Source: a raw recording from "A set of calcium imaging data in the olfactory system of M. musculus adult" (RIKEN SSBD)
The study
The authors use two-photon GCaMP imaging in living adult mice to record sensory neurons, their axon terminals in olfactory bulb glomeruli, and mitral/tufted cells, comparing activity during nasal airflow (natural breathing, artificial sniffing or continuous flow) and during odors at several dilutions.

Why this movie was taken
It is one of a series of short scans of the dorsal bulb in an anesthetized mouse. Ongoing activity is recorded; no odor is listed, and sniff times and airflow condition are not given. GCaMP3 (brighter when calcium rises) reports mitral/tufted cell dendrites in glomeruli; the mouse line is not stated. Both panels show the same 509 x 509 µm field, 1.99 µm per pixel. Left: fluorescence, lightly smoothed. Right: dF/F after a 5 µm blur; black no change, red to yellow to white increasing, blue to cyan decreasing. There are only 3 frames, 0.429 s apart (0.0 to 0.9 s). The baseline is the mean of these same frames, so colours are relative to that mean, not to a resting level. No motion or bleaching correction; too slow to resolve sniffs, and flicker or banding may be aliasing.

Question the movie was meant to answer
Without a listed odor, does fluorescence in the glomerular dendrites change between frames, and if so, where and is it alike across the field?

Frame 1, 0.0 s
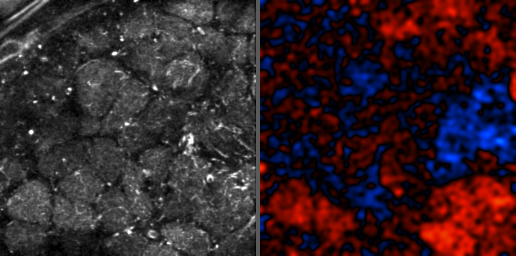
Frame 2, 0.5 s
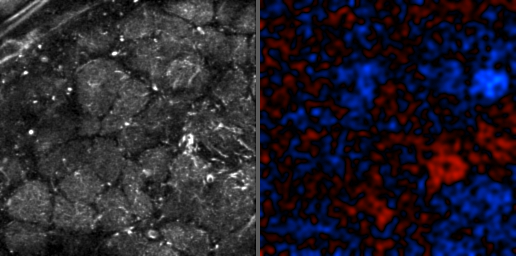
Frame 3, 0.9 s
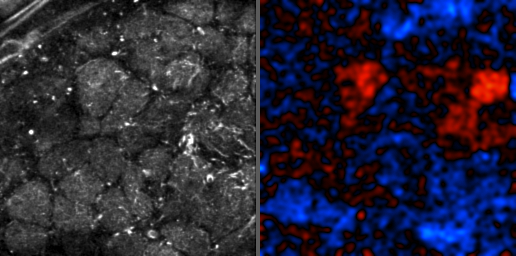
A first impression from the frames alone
Adjacent glomerular territories run in near-opposition on the same scan lines. Seen: the glomerulus goes about -5, -17, +21% around its three-frame mean while the sliver goes about +15, 0, -14%. Shared scan lines rule out line timing and a common gain as the cause of opposite signs. Inference: if both follow one rhythm near 3 Hz, frames step it by roughly a third of a cycle. A rough three-point fit then separates the two peaks by about a third of a cycle, somewhat more than the quarter cycle noted in companion scans. Possible causes are receptor inputs with different preferred sniff phases, interglomerular inhibition, or a slow decline in the sliver unrelated to breathing. The sliver falls monotonically, so a slow decline fits it equally well.

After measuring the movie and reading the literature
An edge strip departs from its neighbours' rhythm
Most active patches in three snapshots of a mouse olfactory bulb fit one shared rhythm of about three cycles per second sampled at different moments of the scan, and a thin strip at the image edge does not, but three frames cannot show why.

One pair in three frames cannot establish a phase relation; there is no breathing trace, calcium-insensitive channel or blockade. With that first, here is what is seen.

Mitral and tufted dendrites fill each glomerulus, and odor-free activity often follows breathing. The glomerulus reads -4.5, -15.6, +20.2% and the strip beside it +17.1, -2.9, -14.2%, with a stable dark gap. Registration, shift simulation and the rest of the border do not explain this. Shared scan lines do exclude line timing and common gain as the cause of opposite net signs.

'Near-opposition' is too strong. Correlation is -0.55, both fall first, and the three-frame baseline forces each course to sum to zero. The 'third of a cycle' comes from the assumed rate: 90 degrees at 2.8 Hz, 122 at 3.1.

The wider field is more informative. Row position explains 87% of course shape among 111 active tiles. One rhythm with one phase, sampled as the scan moves down, fits them with mean cosine 0.87, best at 2.8 Hz, with 109 of 111 tiles agreeing in sign; treating columns as time gives 0.36. Much of the apparent regional variety may thus be scan timing. Against this, reversed rows still reach 0.81, shifted rows up to 0.88, the optimum is broad, and tiles in a territory are not independent. The separate match to 2.8-2.9 Hz in two of three strips makes a breathing rhythm likely (inference), though the needed 29% amplitude exceeds the 8.9% seen there.

On the pair's own lines, 12 of 12 active tiles share the glomerulus's course, including distant territory. The glomerulus fits the shared rhythm and the sliver opposes it (cosine 0.89 to 0.93 against -0.87 to -0.81). The sliver is therefore the exception, not half of a special pair. Its cause is untested: unrelated activity or decline (about 50%), another phase (35%), artefact (10%), inhibition (5%). In strips, 0 of 426 nearby block pairs differ by 98 degrees or more, though distant ones reach 146. Start-of-scan decline is too small alone, and the 6% of opposed strip pairs may be noise.

The likely source, Iwata and colleagues 2017, could not be opened. The nearest paper I opened, PMC7378796, already reports odor-free sniff-locking with varied phases. Nothing new is established. The next step is to include the whole neighbouring structure, scan fast and record breathing.

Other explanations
1) Sliver carries unrelated activity plus decline at scan start (about 50%). FOR: monotonic fall; cycle-mean medians in all 3 strips fall over the first 0.86 s (3.1 to 1.3, 5.3 to 0.5, 5.1 to 2.7%); isolated events in strip 26. AGAINST: sampled as single frames, the start drop is 0.5, 8.3 and 0.5%, in no strip clearly beyond later starts; the largest bin drop is 12% cycle-averaged, 18.5% raw, against 31%. Main-movie tiles have a median fall of only 3.5%.
2) Same rhythm, different phase in the sliver (about 35%). FOR: strips contain coherent phase differences, up to 146 deg at 200-520 um in 26. AGAINST: nearby, 0 of 426 block pairs reach 98 deg (maxima 73 and 57); at 80-200 um, 2 of 439.
3) Interglomerular inhibition (about 5%). FOR: opposite net sign. AGAINST: both fall in frames 1-2; a distant territory rises with the glomerulus. Not testable here.
4) Focus, motion or border artefact (about 10%). AGAINST: checks. Axial motion and the cut-off view remain untested.
MIXED EVIDENCE: opposition this strong occurs in 6.0% and 6.2% of nearby strip pairs, and in 0 of 598 in the breathing band (one strip; the other offered 3). But breathing band plus matched white noise gives on average 1.7% and 8.1%, so part or all of that 6% may be noise. Injected 120-deg pairs are caught 45-53%.

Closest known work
Nearest opened: PMC7378796 (selected passages). Same: odor-free, sniff-locked GCaMP signals with distributed preferred phases, 90-100% of OSN glomeruli locked in anesthetized mice, mitral calcium peaks broadly spread. Differs: OSN terminals and cell bodies, measured sniffs, GCaMP6f; no adjacent-pair opposition in passages read. Left as new: nothing established, only one unexplained edge strip.
PMC6597857 (opened): clean air excited 9.5% of superficial tufted cells and suppressed 21 of 231. Differs: cell bodies, artificial inhalation.
PMC13116878 (opened): glomerulus-specific basal activity, partly airflow-driven. Differs: awake, Twitch-2B, slow scale.
PMC4254087 (opened): adjacent rat mitral cells burst asynchronously with common respiratory drive. Differs: single units, >100 s bursts.
PMC9008203 (opened by keyword): no match.
PMC5179112 (abstract only): respiration-linked excitation and inhibition without odor. Iwata 2017: no PMC id, not opened.

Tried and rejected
Motion: too small. Whole-edge artefact: not seen. The far-right border of strip 26 fluctuates 28%, but is nearly black (mean 0.008), unlike the sliver. Field-mean division: pattern survives. Three-point phase fit: diverges near 2.33 Hz, gap follows the assumed rate. Threshold r<-0.7 would exclude the pair itself; repeated at r<=-0.548.
My first reading, independent ongoing activity as the main account (55%), was dropped: it rested partly on the 6% strip rate, which matched noise can give, and missed the row structure. Start-of-scan decline as a full account: too small.
Processing: the PNGs are smoothed, gamma-coded and 8-bit; dF/F uses the mean of 3 frames, which forces each course to sum to zero and favours opposite signs. Detector offset is not subtracted. Strips were averaged over 56 um depth; 2-D blocks addressed that.

